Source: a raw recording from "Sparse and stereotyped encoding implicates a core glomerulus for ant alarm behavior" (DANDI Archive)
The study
The authors image odour-evoked calcium signals in the antennal lobe, the brain's first smell centre, of living clonal raider ants (Ooceraea biroi). They ask how alarm pheromones are represented across glomeruli and how alike this is between individuals.

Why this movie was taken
It is one of many recordings, from the unilateral alarm pheromone set, in which ants were given alarm pheromones; paraffin oil was the negative control. Here a worker 97-104 days into adulthood receives 48% 6-methyl-5-hepten-2-one from 2.3 to 7.3 s. Olfactory sensory neurons express GCaMP6s (ObirOrco-QF2, 15xQUAS-GCaMP6s), brighter when calcium rises. Right antennal lobe, two-photon; up is lateral, right is anterior, though the picture may be rotated or mirrored. Left panel: fluorescence, maximum projection of 8 of 33 planes (35-140 µm deep, 15 µm apart), dim planes brightened up to 5-fold. Right panel: largest rise among planes over the first two volumes, black 0% or less, white +150%; falls are not shown. 40 volumes, about 1.2 s apart, 0-47.18 s; 0.385 µm per pixel. Depth is lost in projection. Sideways shifts were cancelled, but depth drift and bleaching were not corrected; movement can make speckle, patches or bright edges on the right.

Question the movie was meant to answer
Does fluorescence in the antennal lobe change around the odour pulse, and if so where, when and for how long?

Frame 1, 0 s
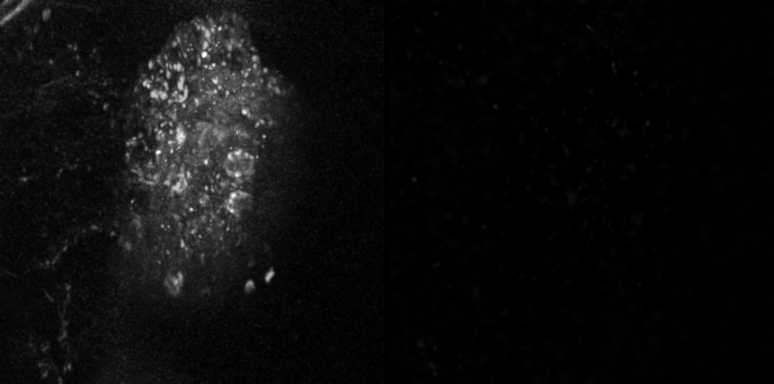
The ant's right antennal lobe is at rest before the odour arrives, and its sensory axon terminals already show up through GCaMP6s at resting calcium. Olfactory sensory neurons in the antenna carry odorant receptors paired with the co-receptor Orco. When a receptor binds its odour, the neuron fires, and its spikes open calcium channels in axon terminals inside the lobe. From work in insects generally, neurons sharing a receptor converge on the same glomerulus, where they synapse onto projection neurons and local interneurons. Clonal raider ants have about 500 glomeruli, so an odour's identity could be carried by which glomeruli light up.

Here, the labelled terminals fill an elongated neuropil. Several ring-like outlines are probably glomeruli with terminals concentrated in their outer shell, though the projection overlays depths. The bright puncta could be axon swellings, dense terminals or autofluorescent granules; brightness alone does not mean activity.

The change map is almost black, as expected because this volume is part of its own baseline, and its faint specks have no glomerular shape. From 2.3 s, the alarm pheromone component 6-methyl-5-hepten-2-one will test whether its receptor neurons drive few or many glomeruli, and how long their calcium stays raised.

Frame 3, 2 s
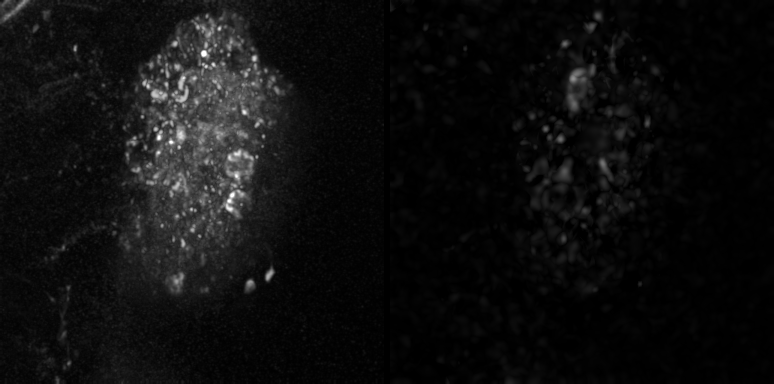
The ant's brain most likely shifted slightly before this volume, because terminals across the antennal lobe change together at 2 s, just as the odour valve opens. Some puncta and curved outlines brighten while others, including a mid-lobe ring, dim in the same step, as expected when different terminals enter the sampled planes. The strongest gain is an elongated, ring-like patch near the probably lateral end, well below the map's maximum. There, a hook-shaped band in the fluorescence view gains a new outer arm.

An odour response is unlikely this early. In other recordings with the same nominal delivery, distinct glomeruli first brighten at about 6-9 s, after the odour has had time to travel and GCaMP6s to respond. Spontaneous calcium entry in the lateral patch remains possible.

The first two volumes define the baseline, so any offset that remains will look like a lasting rise. A real odour response should appear later, fill a stable glomerular outline and strengthen there.

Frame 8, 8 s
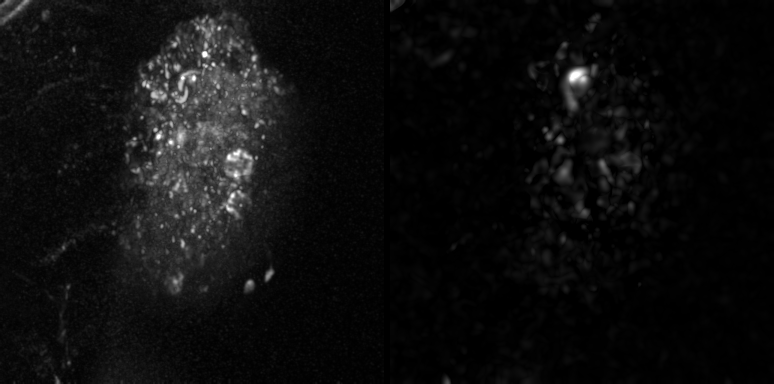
Receptor axons near the probably lateral end of the antennal lobe brighten during the pulse, but this is probably not a response to the odour. The patch was weak at 4 s, rose clearly by 5 s and reached the map's maximum at one end by 6 s. In other recordings with the same delivery, distinct glomeruli first brighten at 6-9 s, and in a repeat of this odour in the same ant this site gave no comparable rise by 12 s.

Its shape is also unlike a whole glomerulus. The outer arm of a hook-shaped band lengthens and roughly doubles in brightness while the inner hook stays nearly constant. Since few neighbours change after 4 s, spontaneous calcium entry near the arm is possible, but so is local displacement that brings the arm into a sampled plane.

At mid-lobe, a round glomerulus on the probably anterior side begins to brighten at 7-8 s, by about 30% at 8 s. Its outline is unchanged, so receptor neurons there may now be firing, at a delay that suits odour travel and sensor rise. The other mid-lobe blobs have hardly grown since 2 s.

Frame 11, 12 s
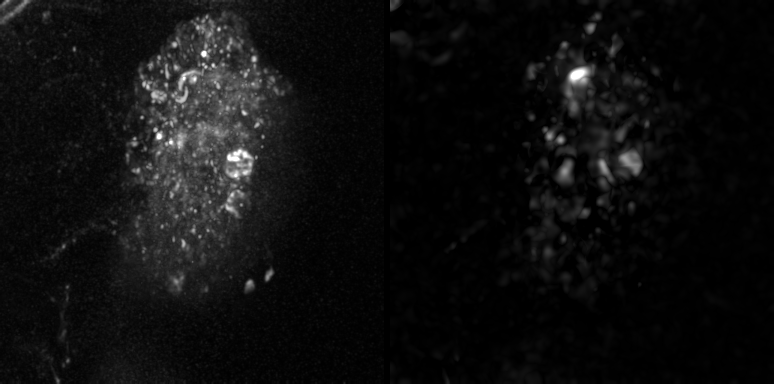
Receptor neurons feeding the round anterior glomerulus at mid-lobe are probably responding to the odour: their terminals now hold clearly more calcium. The rise, just visible at 7-8 s, fills most of the outline by 10 s and levels off at about 60% above the start by 11-12 s. Shell and centre brighten together without a change in outline, which fits calcium entry and not a shifted edge.

The same glomerulus brightens at 8-10 s in a repeat of this odour in the same ant, but not when this ant receives 4-methyl-3-hexanol. Rising mostly after the pulse's nominal end at 7.3 s is therefore no objection: odour travel, lingering odour and slow GCaMP6s could all add to the delay.

The lateral region keeps its elongated tail, and one end spreads at the map's maximum instead of clearing. That persistence, with its early start, still suits spontaneous calcium or displaced terminals better than the odour. More speckle across the lobe and faint changes outside it by 12 s point to continuing drift.

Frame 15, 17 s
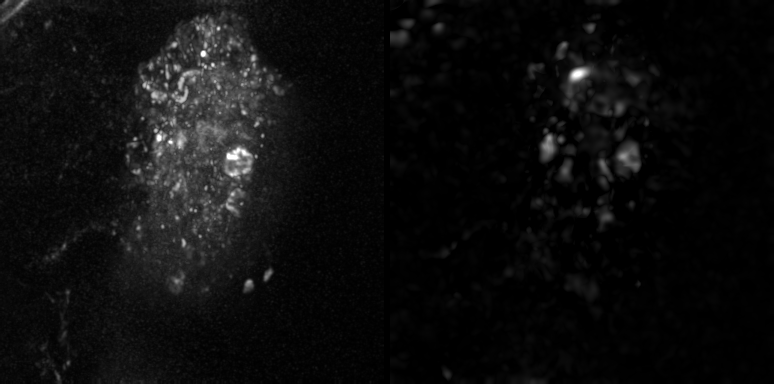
Receptor terminals on the probably posterior side of mid-lobe also take up calcium at 13-15 s, perhaps as a second, slower odour response, before the brain shifts in depth at 16-17 s. Puncta and a soft area beneath them brighten by about 30%. The same site brightens at 13 s in a repeat of this odour in the same ant, and a similarly placed site does so by 11 s in another ant. Drift had not stopped, so displacement may contribute.

A soft patch between the lateral crescent and the round anterior glomerulus also appears at 15-16 s. Then, within one volume, it and several mid-lobe blobs dim, patches outside the lobe change too, and the posterior patch becomes fuller.

The anterior glomerulus falls from nearly 70% to about 45% above its start in that one step, with brightening and dimming interleaved across its outline, so this is a changed section and not calcium clearance. About ten seconds after the pulse, lingering odour or continued firing probably sustains the rest of its rise, since GCaMP6s decay alone is unlikely to.

The lateral crescent has faded only slightly and is smaller at 17 s.

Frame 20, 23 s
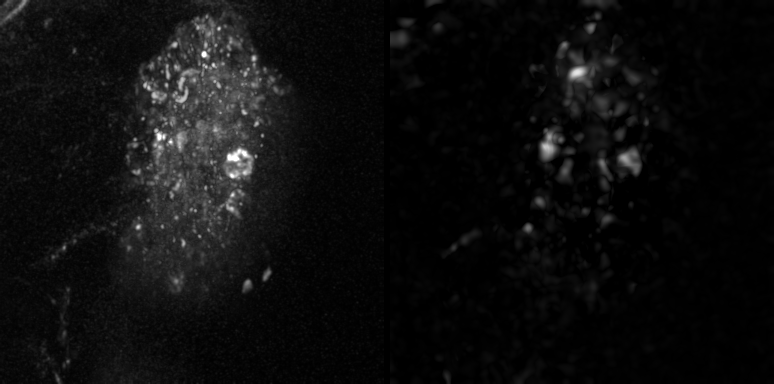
No receptor neurons show a clear new odour response 10 to 16 s after the pulse, but terminals in the round anterior glomerulus remain loaded with calcium. Its shell and centre both stay about 50-70% above their starting level, and its ring outline persists. The rise now occupies an angular part of that outline because the section through it changed at 17 s; firing that outlasts the pulse, perhaps driven by lingering odour, still explains the brightness better. In another ant given this odour, a similarly placed glomerulus also stays bright for more than 30 s.

The posterior patch has become fuller and brighter since 17 s, which may be continued calcium entry, displacement or both. Small blobs and puncta appear in the medial half and between the larger patches, and a thin process outside the lobe comes and goes, pointing to shifting depth.

The lateral crescent stays strong to about 21 s, then dims modestly by 23 s. Its slow fade fits neither a brief calcium load nor the timing of the odour.

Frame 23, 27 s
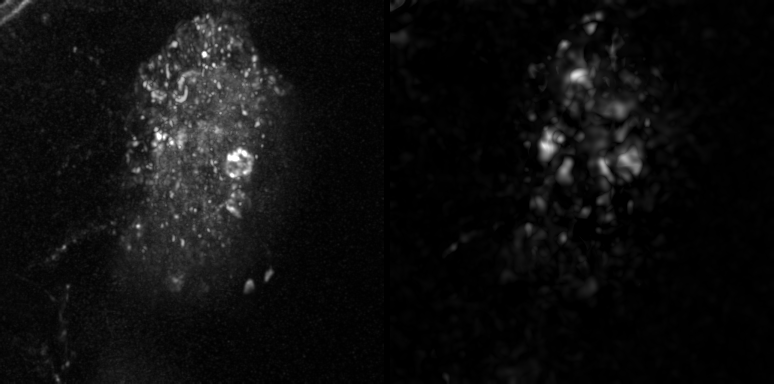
The antennal lobe still looks displaced in depth, and no new receptor-neuron response clearly tied to the odour emerges 16 to 20 s after the pulse. A broad, soft patch between the lateral crescent and the round anterior glomerulus strengthens by 24-25 s and persists. Its size and smoothness would suit terminals of one glomerulus taking up calcium, but the same patch was present at 15-16 s and weakened at the 17 s shift. Narrow mid-lobe blobs and a thin branched outline near the lateral end strengthen with it now. Just medial to the anterior glomerulus, a small looped structure in the fluorescence view becomes a wedge by 25-27 s, and a patch outside the lobe fades. Together these favour a different section through the tissue.

The anterior glomerulus regains area and some brightness, back to about 60% above its start, so its receptor neurons probably remain active. The posterior patch also holds. The lateral crescent hardly falls further, so its dimming by 23 s was probably not steady calcium clearance.

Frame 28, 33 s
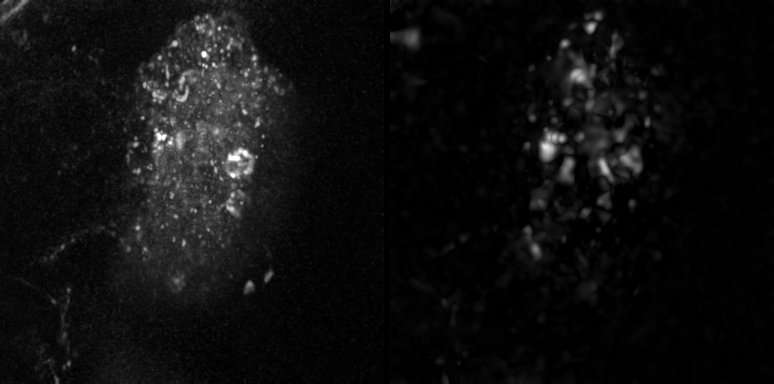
Receptor terminals in the anterior glomerulus still hold raised calcium about 25 s after the pulse, while most other changes suggest a moving section. The glomerulus stays close to 50% above its starting fluorescence. In another ant given the same odour, a similarly placed glomerulus remains bright even longer, so persistence here does not count against an odour response; continued firing or lingering odour could sustain it, and an offset may add to it.

The soft patch between the lateral crescent and the anterior glomerulus weakens by 28 s and is mostly gone by 29-30 s. Neighbouring mid-lobe blobs keep nearly the same outlines, so a brief spontaneous burst is possible. However, the patch had already appeared at 15-16 s and faded with the 17 s shift, so a recurring depth position is at least as likely.

Elsewhere, drift seems the better explanation. A small spot on the medial-posterior side sharpens at 31 s as a patch outside the lobe brightens and a nearby thin process fades. The lateral crescent dims modestly, and the posterior patch stays raised.

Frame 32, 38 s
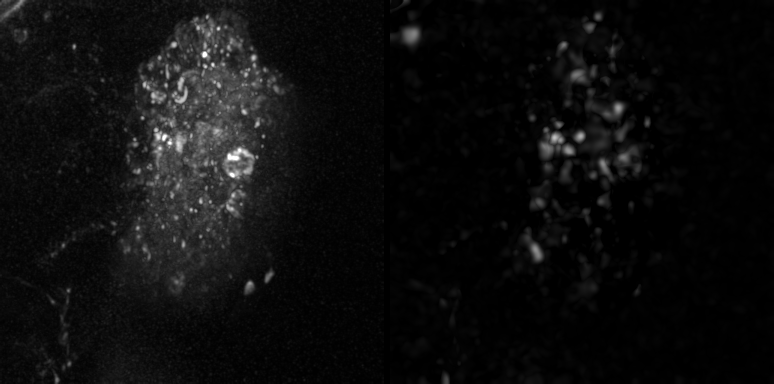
The ant's lobe seems to have shifted in depth again, mainly between 36 and 38 s, rather than receptor neurons responding 30 s after the pulse. The round anterior glomerulus, the posterior patch and the narrow mid-lobe blobs all weaken. Meanwhile, small round spots next to the posterior patch strengthen from about 35 s, and a patch outside the lobe becomes rounder and brighter. Terminals clearing calcium would not alter tissue outside the lobe, although bleaching could add to the dimming. Even so, the anterior glomerulus stays about 30% above its starting fluorescence.

Between the lateral crescent and the anterior glomerulus, a curved band with one bright end stands out at 38 s, after a weaker spot there at 35 s. Spontaneous firing is possible, but the band is narrower than the earlier soft patch in this area and appears with the shift.

The lateral crescent has lost about half its rise since 33 s but remains visible, so slow calcium clearance there cannot be separated from displacement.

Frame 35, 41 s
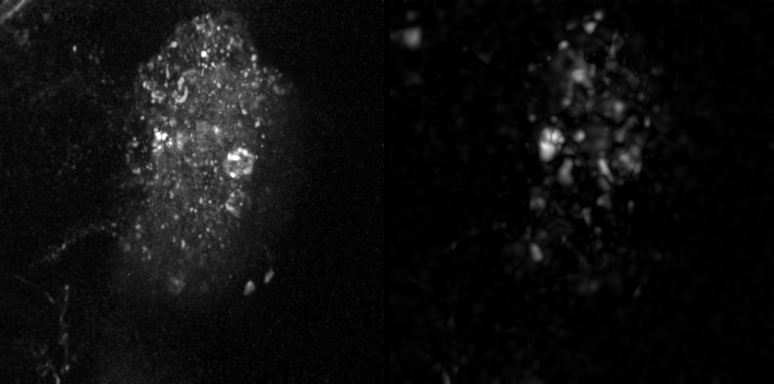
The antennal lobe probably moved part of the way back in depth between 39 and 40 s, so receptor-neuron firing is not needed to explain most of this change. The posterior patch, weakened at 38 s, jumps within one volume and nears the map's maximum by 41 s, while the round spots beside it on the anterior and medial side fade or disappear. Over the same step, narrow mid-lobe blobs recover, the lateral crescent gains a soft surround and an arm, and a thin process outside the lobe becomes clearer.

The posterior terminals also brighten in the fluorescence view, so a burst of calcium entry there is possible. More than 30 s after the pulse, however, it would more likely be spontaneous than evoked.

The anterior glomerulus refills at 39-40 s and eases slightly by 41 s, so bleaching cannot have caused most of its 38 s dimming. The curved band from 38 s breaks down to a fading spot within a soft patch, in keeping with a changing section.

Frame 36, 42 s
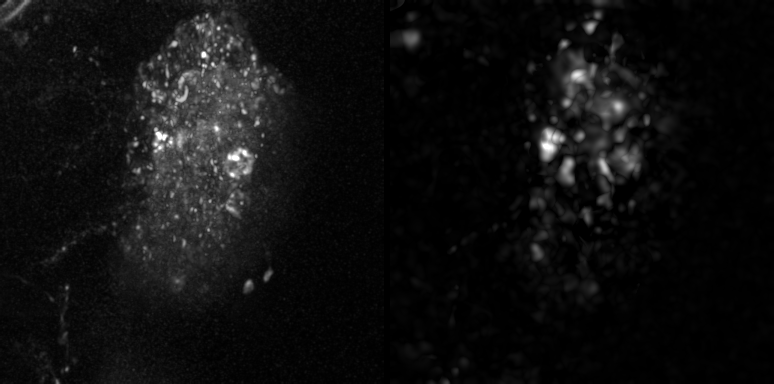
Terminals in the soft patch between the lateral crescent and the round anterior glomerulus brighten again, but a returning depth position may explain this better than renewed firing. Within one volume the patch becomes broad and smooth around its bright spot, much as at 15-16 and 24-27 s. The lateral crescent and its tail, the posterior patch and a mid-lobe blob strengthen in the same step, which a purely local, spontaneous calcium rise would not explain.

In the fluorescence view, the small looped structure medial to the anterior glomerulus again narrows to a wedge, as it did by 25-27 s, and the patch outside the lobe flattens and dims. The soft patch may therefore appear when the brain sits at a particular depth.

The lateral crescent's gain comes nearly 35 s after the pulse, so displacement or spontaneous firing is more likely than odour. The anterior glomerulus is still about 40% above its starting fluorescence, and the posterior patch stays near the map's maximum.

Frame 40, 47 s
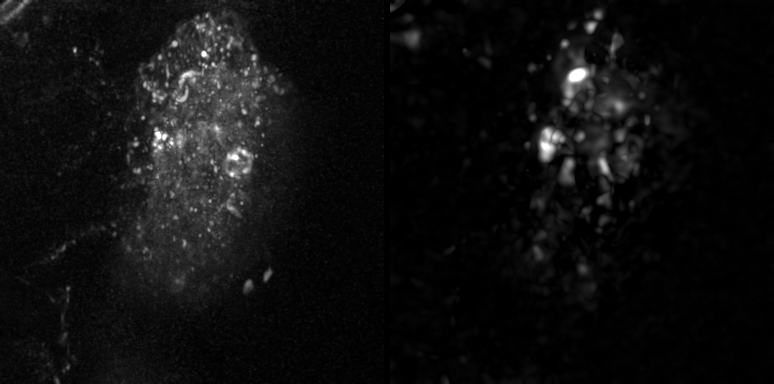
Axons or terminals at one end of the lateral crescent may now be taking up calcium, although sampling of a brighter part of the same structure remains possible. Within one volume, by 44 s, this spot condenses into a compact oval at the map's maximum, then enlarges and holds to 47 s. In the fluorescence view, the outer arm of the matching hook-shaped band reaches about twice its starting brightness while the inner hook stays nearly constant. Most neighbouring blobs keep their outlines through 46 s, so a lobe-wide shift explains this poorly. Starting about 36 s after the pulse, such firing would probably be spontaneous, and its likeness to the rise at 5-8 s makes that earlier rise harder to credit to the odour.

The soft patch dims only modestly from 44 s. The anterior glomerulus becomes patchier and falls to little more than 20% above its starting fluorescence, through calcium clearance, bleaching, drift or a mixture. The patch outside the lobe is dimmer too.

The anterior rise at 7-12 s is therefore the best candidate for an odour response in this recording.

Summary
Olfactory receptor neurons carry odour information from the ant's antenna into glomeruli of the antennal lobe. When they fire, calcium enters their axon terminals and GCaMP6s brightens. Around 2 s, as the valve opened for 6-methyl-5-hepten-2-one, many terminals across the lobe changed together, suggesting a depth shift from baseline. A lateral patch then rose by 5 s and reached the map's maximum by 6 s, probably too early for the odour. From 7-8 s, a round anterior glomerulus brightened within a stable outline, levelling off at about 60% above its start by 11-12 s. A posterior site followed at 13-15 s. A shift at 16-17 s changed the section through the anterior glomerulus, but it stayed near 50% above its start to about 33 s and above 20% at 47 s. A soft patch came and went at 15-16, 24-28 and 42-47 s, probably with depth. The lateral spot faded by 38 s and rose again at 44-47 s. Most of the lobe showed no strong rise, although decreases were not displayed.

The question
Fluorescence does change around the pulse, and the most convincing response is the anterior glomerulus. It starts at 7-8 s and outlasts the pulse by at least 25 s, though drift and bleaching blur its end. It brightens at 8-10 s in a repeat of this odour in the same ant, but not when this ant receives 4-methyl-3-hexanol, which instead brightens other glomeruli. In another ant given this odour, a similarly placed glomerulus brightens from 8 s and stays bright. The posterior site is a weaker candidate: it also brightens at 13 s in the repeat, but drift occurs there in both recordings. The lateral rise is probably not evoked, because it starts early, is not repeated with the odour in this ant and returns without it at 44 s. No oil control was compared, so a response to the delivery itself is excluded only as far as 4-methyl-3-hexanol excludes it.

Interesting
1. The anterior glomerulus stays raised long after the nominal pulse, whereas in this ant the glomeruli brightened by 4-methyl-3-hexanol largely recover within about 20 s. The ketone may linger at the antenna, or its receptor neurons may keep firing. Confidence is high for persistence, low for its cause. Measuring odour at the antenna while recording receptor spikes and varying concentration would separate these.

2. One arm of a lateral hook-shaped band brightens twice, while its inner hook hardly changes. It could be spontaneous calcium in axons or terminals, or a bent structure moving through the sampled planes. Confidence is low. A calcium-insensitive red marker, fine depth sampling and odour-free recordings would tell.

3. Several glomeruli look hollow, with labelled terminals around their edges. In honeybees, some receptor axons branch mainly in the outer part of glomeruli (PMC4148592). In the anterior glomerulus, however, centre and shell brighten together, so active terminals may not be confined to its shell, or the projection may overlay shell on centre. Confidence is moderate for the rings, low for synapse position. Dense imaging of fixed lobes, labelling receptor axons, synapses and projection neurons, would test it.

